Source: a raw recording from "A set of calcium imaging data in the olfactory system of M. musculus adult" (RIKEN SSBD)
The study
The authors use in vivo two-photon GCaMP imaging in the adult mouse olfactory system, from sensory neurons to mitral/tufted cells, to compare activity during nasal airflow and during odors at several dilutions.

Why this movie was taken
It is one trial of a concentration series that also includes blank trials and valeraldehyde mixtures. The mouse is tracheotomized, with artificial sniffing (inferred, one cycle per 0.6 s). The odor is a mixture containing benzaldehyde, 1:300 (inferred from the file label; proportions unknown). GCaMP3, brighter when calcium rises, reports mitral/tufted cells, inferred to be dendrites in glomeruli. Both panels show the same 509 x 24 µm strip, 0.66 µm per displayed pixel. Top: fluorescence, fixed contrast. Bottom: dF/F against the mean of 48-53 s, blurred by 4 µm: black no change, red +30%, yellow +80%, white +150% or more, blue -25%, cyan -50%. 207 frames, 0.106 s apart, each the mean of 3 scans, cover 48.0 to 69.8 s of a 73 s recording. Odor time was not recorded; onset near 55 s is inferred from sampled trials of the series, and the offset is unknown. There is no motion or bleaching correction, so drift or dimming can mimic signal.

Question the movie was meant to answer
Does fluorescence change along the strip around the inferred odor time, and if so where, when and in which direction?

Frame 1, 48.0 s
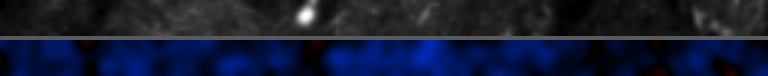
This strip crosses the glomerular layer of the olfactory bulb, where the axons of sensory neurons sharing one odorant receptor converge on the apical tufts of mitral and tufted cells. Glutamate released by those axons depolarizes the tufts, calcium enters, and GCaMP3 brightens. Periglomerular and short-axon cells can inhibit both the axon terminals and the tufts, so an odor may raise calcium in some glomeruli and lower it in others. Nasal airflow alone can also drive sensory neurons, partly through their mechanical sensitivity, so artificial sniffing may impose a rhythm before any odor arrives. The trial asks which tufts a benzaldehyde-containing mixture moves away from that airflow-driven state, and in which direction.

The tissue is now in its pre-odor state. Broad, finely textured patches, probably dendritic tufts, are separated by dimmer gaps, and one compact bright body about 10 µm wide with a short process is probably a tufted cell soma. Calcium signal across many patches, most clearly in the middle of the strip, sits modestly below the 48–53 s mean. Because that mean averages several sniffs, the tufts may be in the trough of a cycle; slow drift or noise could look the same, and one frame cannot decide. It is not evidence of odor inhibition.

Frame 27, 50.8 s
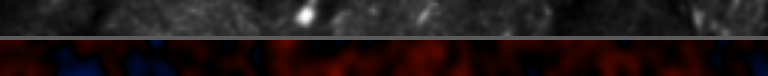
The tufts are swinging above and below their baseline every 0.6 s, several seconds before the inferred odor onset. In the middle tufts, calcium signal peaks near 48.3, 48.9, 49.4, 50.0 and 50.6 s, about 4-10% above the mean, and falls about 5-10% below it in between; at 50.8 s it is already coming down from a high. The spacing matches the inferred artificial sniff. Each airflow pulse probably drives sensory axons to release glutamate, with calcium clearance between pulses, though GCaMP3 smooths the rhythm.

So regular a rhythm rules out slow drift as the cause of the 48.0 s low. The middle tufts swing most, while the bright soma barely changes, which argues against uniform brightness flicker; small focus shifts remain possible. The dim patch before the far bright tuft also seems to swing less, but an unsubtracted detector offset flattens fractional changes where the tissue is dim. An odor response must exceed this rhythm or outlast a cycle.

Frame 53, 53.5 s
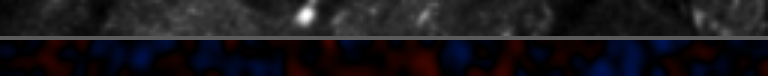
The tufts are still following the probable airflow rhythm, with no sustained odor response yet. Calcium signal keeps its 0.6 s beat, with highs near 51.2, 51.8, 52.4 and 53.0 s and troughs of similar depth near 51.6, 52.1, 52.8 and 53.4 s; at 53.5 s it is rising again from a trough. Widely separated patches move almost together, as expected if one airflow pulse excites many receptor-specific inputs at once, although the dim patch before the far tuft peaks about 0.1 s after the others.

Tufts in the middle swing most, roughly 10% either way, and a bright process-like structure among them swings about 10-15%; the soma swings least. Stronger airflow input, or indicator filling more of the active dendrite, could explain this. The texture stays in place, but breathing or heartbeat could still shift focus slightly. The 52.1 s low is a cycle trough, not inhibition, because it matches its neighbours and recovers within half a second.

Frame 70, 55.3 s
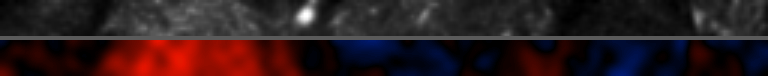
The first odor-like response has begun: one glomerulus's mitral/tufted dendrites are filling with calcium while most neighbours stay near baseline. Their GCaMP3 signal is slightly low at 55.0-55.2 s, then about 20-30% up at 55.3 s across a textured patch roughly 100 µm wide, with a weaker rise extending toward the bright soma. The timing matches the inferred onset, so sensory axons tuned to a mixture component are probably releasing glutamate together onto this tuft.

The soma and the tufts just beyond it do not rise, which argues against a focus shift or stronger airflow. Before this, the patch followed each sniff only about half as strongly as the middle tufts, so a rise several times its usual swing, without them, needs a separate drive. The airflow rhythm has kept its regular 0.6 s beat up to this point. Slightly low signal beyond the soma is within earlier swings, so inhibition is not shown.

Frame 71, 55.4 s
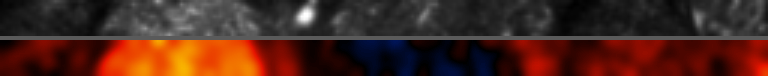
The responding glomerulus is taking in calcium very fast: its tuft signal roughly doubles in about 0.1 s, from 20-30% to around 40-60% above baseline. That is several times the airflow swing, so an odor response is now much more secure. The whole patch climbs together and stops sharply at its edges, while the weak shoulder toward the soma grows only from about 10% to 17%. This fits one glomerulus, where sensory axons sharing a receptor release glutamate onto many tufts at once, probably amplified by glutamate spillover and electrical coupling between the dendrites. GCaMP3 lags calcium, so the input probably began slightly earlier.

Farther along, the dim patch and far tuft turn from near or below baseline to about 10-20% above it. The middle tufts, usually the strongest airflow followers, sit near baseline although the rhythm predicts a sniff high of about 7% now. A common airflow pulse therefore explains the rises poorly, and these tufts may be missing their pulse. Weaker odor input to the dim patch and far tuft is possible, and so is inhibition in the middle, but one frame establishes neither.

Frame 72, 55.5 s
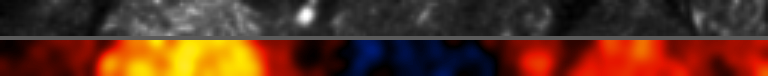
A second glomerulus is probably joining the odor response, about 0.1 s behind the first. In the dim patch before the far tuft, dendritic calcium signal climbs from 10-20% to roughly 25-45% above baseline, and a smaller spot in the neighbouring tuft reaches about 35%. This exceeds the earlier airflow swings, so the weak rise at 55.4 s now looks like the start of odor input. Its sensory axons may carry a receptor less sensitive to the mixture, needing more odor or time to fire. The unsubtracted detector offset weighs most in this dim patch, so its true fractional gain is probably larger; spread from out-of-focus tufts could contribute.

The first glomerulus is still gaining calcium, to about 55-80%, but by a smaller step than before, perhaps as input levels off or inhibition begins. The middle tufts stay slightly low for a third frame, so the airflow high due near 55.4 s has failed to appear there. Their level is still within the earlier range, but the missing pulse hints that the odor suppresses them. Lateral inhibition could do this, as could weaker release from their own axons.

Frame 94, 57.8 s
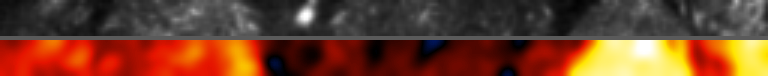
The two main glomeruli have now diverged: the first responds fast and fades, while the second starts later and is sustained. Dendritic calcium in the first plateaus from about 55.9 to 56.6 s, mostly 80-130% above baseline, then falls to about 20-60%. The second dips to about 65% at 56.3 s, then climbs in sniff-timed pulses whose highs pass 100% and whose lows stay near 75-80%; the far tuft follows a similar course, with highs near 90-100%, so it has joined the response.

Because these two persist, odor removal alone poorly explains the first's decline. Receptor adaptation, or periglomerular inhibition of its axon terminals and tufts, is more likely. Its edge nearest the soma fades last, so its dendrites may not all share the same drive. The dips, shared by the middle tufts, reflect the sniff rhythm. A narrow patch just before the second glomerulus also rises, to about 35% at 56 s, and fades along with the first.

Tissue before the first glomerulus rises unevenly to about 25-45%, while the soma rises less than 10% and the middle tufts swing around baseline, showing selectivity. The second's later start no longer supports my suggestion of lower sensitivity.

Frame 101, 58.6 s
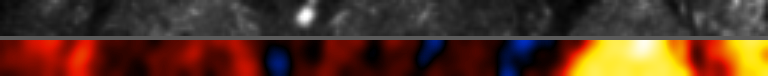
The odor response is now paced by sniffing, while the first glomerulus drops out. Over one cycle, dendritic calcium in the second glomerulus falls from mostly above 100% to about 80% at 58.2 s, then jumps to about 110-115% by 58.4 s. The middle tufts swing together with it, from about 10% above baseline to slightly below and back, and so does the tissue before the first glomerulus. The highs are about 0.6 s apart, so this supports the artificial-sniff rhythm. The fast rise and slower fall fit a brief burst of glutamate from the axons, followed by calcium clearance and slow indicator decay.

The first glomerulus rebounds only to about 30% at 58.2-58.3 s and is already falling when its neighbours peak, ending near 5-20%. Each sniff therefore still excites it early but the response is cut short. Odor is probably still arriving, so its axons may be adapting or failing at high drive, or its terminals and tufts may be inhibited within the sniff. That mismatch, and the soma's steadiness, argue against a focus shift.

The low spot beside the soma outlasts the trough, but slight drift could cause it. The patch before the second glomerulus is also low at 58.6 s, and it has been fading with the first, so it may share that input.

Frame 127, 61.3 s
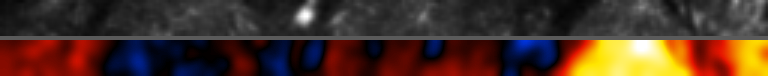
The first glomerulus has lost its odor response and now sits at or slightly below its pre-odor level, while the second keeps responding. At 59.0 s, the first's dendrites near the soma still reach about 25-30%, so "drops out" was premature for that edge. All the tufts dip near 60.0 s, in a sniff trough. When the middle tufts peak at 60.2, 60.8 and 61.4 s, much of the first stays roughly 5-10% below baseline and barely pulses; it is patchy around baseline at 61.3 s. The patch before the second glomerulus has sunk with it, to about 5-15% below.

Receptor adaptation or a failure of the axons at high drive could end the odor response and remove airflow-driven input too. Inhibition by periglomerular or short-axon cells could also do this. In other mice, suppressed calcium in mitral/tufted cells almost always came with suppressed glutamate input (PMC8059884), which favours loss of axonal release. Slight drift or dimming could still produce so small a deficit.

The second glomerulus cycles between about 80 and 115%, so its odor input probably continues, while the far tuft's sniff highs fade from about 90% to 70%. The middle tufts' highs grow to about 11-16%, twice their pre-odor size, so they too gain some drive. The tissue before the first also stays raised, at about 20%.

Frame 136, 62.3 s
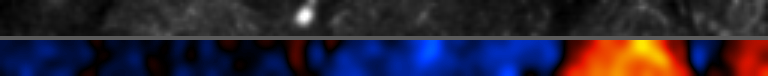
The odor drive is probably ending: most responding dendrites lose calcium together, and no full sniff rebound follows, although the interval exceeds one 0.6 s cycle. The second glomerulus falls from about 100% to mostly 40-70% above baseline, and the far tuft from around 70% to about 25-45%, fastest before 61.8 s. The tissue before the first glomerulus drops from about 17% above to roughly 7% below. A blank trial of the same series ends its own weaker response at about the same time, so delivery probably stops near 61.4 s. Less glutamate release from sensory axons, with calcium clearance and slow GCaMP3 decay, would explain the lingering signal.

The middle tufts sink to about 10-20% below baseline, and their process-like structure to about 20-25%, beyond its pre-odor swing. Even averaged over a whole sniff they sit clearly low, so this is more than a trough. Post-odor inhibition or weakened airflow drive could do this; drift is also possible. The first glomerulus instead edges back to around baseline at 62.0-62.2 s, which argues against uniform dimming and weakly fits relief from inhibition or adaptation. The soma stays steady.

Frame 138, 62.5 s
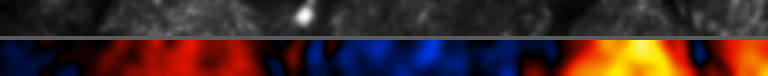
The first glomerulus is switching back on. Its dendrites climb from around baseline to about 5% above it and then to 10-25% in roughly 0.2 s, across the same patch that responded at 55.3 s. The second glomerulus also regains calcium, from mostly 40-70% to about 45-90%, and the far tuft reaches about 45%. A new sniff pulse probably drives all three. The middle tufts, usually strong airflow followers, recover only slightly and stay about 5-15% low, so airflow alone or a focus shift explains this poorly.

The first glomerulus's return after silence, about 1 s after its neighbours' drive collapsed, suggests that its block is lifting. If odor concentration is falling, its sensory axons may be recovering from adaptation or depolarization block, or its terminals and tufts may be released from inhibition. Post-inhibitory rebound could look the same, and one pulse cannot decide.

The second's rebound shows that its axons are still being driven on each sniff, so some odor probably lingers in the nose after delivery ends.

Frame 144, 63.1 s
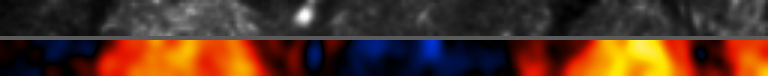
The first glomerulus is now responding sniff by sniff, and more strongly each time. Its dendritic calcium peaks near 30-35% above baseline at 62.6 s, falls to about 10-20% by 62.9 s, then jumps to about 40-60% by 63.1 s. One cycle separates the pulses, so sensory axons are probably releasing glutamate again on each sniff. The second glomerulus pulses too, but without that growth: about 85-110%, down to 55-80%, and back to about 70-100%.

A second, larger pulse makes one-off rebound less likely and favours a block that is progressively lifting. Falling odor could relieve adaptation or depolarization block of the axons, or inhibition of their terminals and tufts; calcium alone cannot separate these.

The first rises by 63.0 s, about 0.1 s before the second, echoing their order at onset. That suggests a stable difference in latency within the sniff. The middle tufts stay mostly 5-15% low despite a small upswing, so airflow alone explains the growth poorly.

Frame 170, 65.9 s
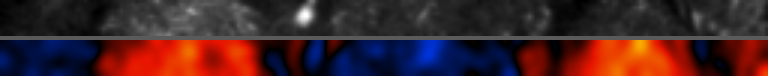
The first glomerulus has recovered to rival the second, whose drive is now fading. At times three sniff cycles apart, 63.1 and 64.9 s, the first's dendritic calcium grows from about 35-65% to 45-80% above baseline, while the second's drops from about 50-90% to 35-75%. The first's sniff highs are largest at 64.4 s and slightly smaller afterwards, and by 65.9 s it is in a trough at 20-40%, much as at 64.1 s, so its growth has levelled off; the second has sunk further, to 30-50%.

Opposite trends argue against a common change in airflow or focus. Falling odor could explain both: the first's axons or terminals escape adaptation, depolarization block or inhibition, while the second's simply receive less drive. Delayed, receptor-specific adaptation in the second remains possible.

The middle tufts keep swinging with each sniff, but their average over a whole cycle climbs slowly, from about 9% below baseline near 63 s to about 3% below near 65 s and 1% below near 66 s. A slow recovery like this supports a real, temporary suppression after the odor, not just deep sniff troughs. Inhibition or weakened airflow input could cause it; one-way drift would not reverse.

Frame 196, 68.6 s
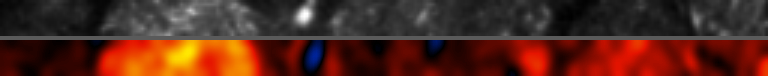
The second glomerulus is losing its odor drive while the first keeps responding to each sniff. Between matching sniff phases three cycles apart, 66.8 and 68.6 s, the first's dendritic calcium stays at about 35-70% above baseline, but the second's falls from 25-50% to 20-30%. At the 65.9 and 67.7 s troughs, the first stays near 20-40% while the second drops from 30-50% to 15-30%. The second still pulses, but its swing shrinks.

If odor is washing out, this fits a more sensitive first glomerulus: high odor suppresses it through axon depolarization block, adaptation or inhibition, while residual odor still excites it. In awake mice, the more sensitive mitral/tufted glomeruli also tend to respond less as concentration rises further (PMC11908152). The second's earlier fading therefore revives my suggestion of its lower sensitivity, though receptor-specific adaptation could also explain it.

The middle tufts swing evenly, from about 5-10% below baseline to about as far above, so their earlier suppression is over and airflow drive persists. The spots beside the soma and on the same flank of the process-like structure stay low; the soma has moved about 1 µm along the strip, which can explain both.

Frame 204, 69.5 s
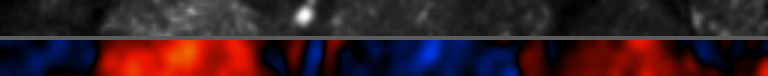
The glomeruli are still sniff-driven, but their pulses are out of step. The first glomerulus's dendritic calcium is in a trough at about 25-50% near 68.9-69.0 s, returns to 35-65% at 69.1-69.2 s and is falling again by 69.5 s. Nearly equal peaks one 0.6 s cycle apart suggest that its axons' drive has reached a plateau. The middle tufts peak with it, about 5-10% above baseline, then drop about as far below.

The second glomerulus peaks later, at about 25-30% at 69.3-69.4 s, when the others are already falling, then sinks to about 15%. This repeats its lag at odor onset and at 63.1 s. It also peaked about 0.1 s after the middle tufts under airflow alone, so the lag is probably a lasting property of its slower or weaker axonal recruitment, and not a product of this odor dose.

The process-like structure rises above baseline with the middle tufts at 69.1 s, so airflow still drives it. The low spot beside the soma barely pulses, which fits drift better than inhibition.

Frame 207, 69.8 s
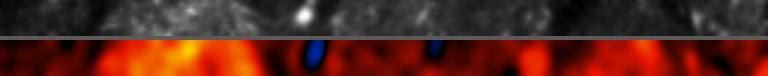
Another sniff pulse is recruiting the glomeruli, the first again leading. Its dendrites gain calcium by 69.6 s, while the middle tufts are still about 5-10% low, and reach about 30-60% above baseline by 69.8 s. The middle tufts jump only at 69.7 s, ending about 5-15% above baseline. Before the odor the first peaked slightly after them, so residual odor probably brings its axons to threshold sooner than airflow alone recruits the others.

The second glomerulus climbs modestly, from about 15% to about 20-35%, so its fading has slowed or paused; its peak may lie beyond this last frame. The middle tufts again reach their normal highs, so their suppression after the odor was temporary, while the steadily low spot beside the soma fits drift.

Overall, the mixture excited selected glomeruli on top of a shared airflow rhythm: the second was sustained, then faded, while the first responded, fell silent and returned. Suppression at high odor is plausible, but calcium alone cannot identify its mechanism.

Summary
In olfactory glomeruli, sensory axons sharing one receptor excite mitral/tufted dendrites, while local interneurons can restrain both. From 48 to 55 s, dendritic calcium rose and fell modestly across many patches every 0.6 s, matching artificial sniffs. At 55.3 s one glomerulus about 100 µm wide began filling with calcium, reaching 40-60% above baseline by 55.4 s and 80-130% near 56 s. A second followed about 0.1 s later and cycled between about 75 and 115% with each sniff until about 61.4 s.

The first faded meanwhile and sat at or just below baseline by 61 s. After a common fall near 61.4-61.8 s, it returned from 62.5 s in growing, sniff-timed pulses, peaking at about 65% at 64.4 s and still 30-60% at 69.8 s, while the second sank to 20-35%. Washing-out odor probably released the first from adaptation, depolarization block or inhibition while depriving the second of drive. The middle tufts mainly followed airflow but missed one pulse at odor onset and dipped for about 3 s after the fall; the soma changed little.

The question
The movie answers this clearly for increases and partly for decreases and timing. The first glomerulus rises at 55.3-55.4 s, far beyond the pre-odor swings; the second and the far tuft follow from 55.4-55.5 s. Calcium decreases in two places: the first glomerulus falls slightly below baseline around 61 s, and the middle tufts, averaged over each sniff, fall about 10% near 62.6 s and recover by 66 s. The low spot beside the soma matches about 1 µm of drift.

The blank trial needs care. It also rises from about 55.8 to 61.5 s, with peaks of 50-57% in both glomeruli and 30% in the middle tufts, so delivery itself, or leftover odor, excites this tissue. The odor trial starts earlier, is about twice as large, and alone of these two shows the first glomerulus fall silent and return, and the middle tufts dip. The shared fall suggests that delivery ends near 61.4 s, although no stimulus time was recorded.

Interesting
1. The first glomerulus responds, falls silent and returns. In the benzaldehyde 1:100 trial it also falls silent and stays so to the end, while with weak valeraldehyde mixture (1:8100) it responds throughout. High odor may therefore suppress its output, as in sensitive glomeruli elsewhere (PMC11908152). I am confident of the sequence, but not the mechanism. Image axon calcium and glutamate release across dilutions, then block presynaptic GABA-B receptors; persistent silence would favour adaptation or depolarization block.

2. A patch about 35 µm wide before the second glomerulus rises, falls below baseline and returns with the first, not with its neighbour. It follows the first in both 1:100 trials too, so drift is unlikely. It may belong to a glomerulus with similar tuning. My confidence is moderate. Map it with a depth stack and an odor panel.

3. The second glomerulus lags the first at onset and in later sniffs. It also lagged the middle tufts by about 0.1 s before the odor, so this may be a fixed trait of its input. My confidence is moderate, because sampling is 0.1 s and the indicator is slow. Record the sniff pump and use fast line scans; a lag that stays the same across concentrations would favour a fixed trait over sensitivity.

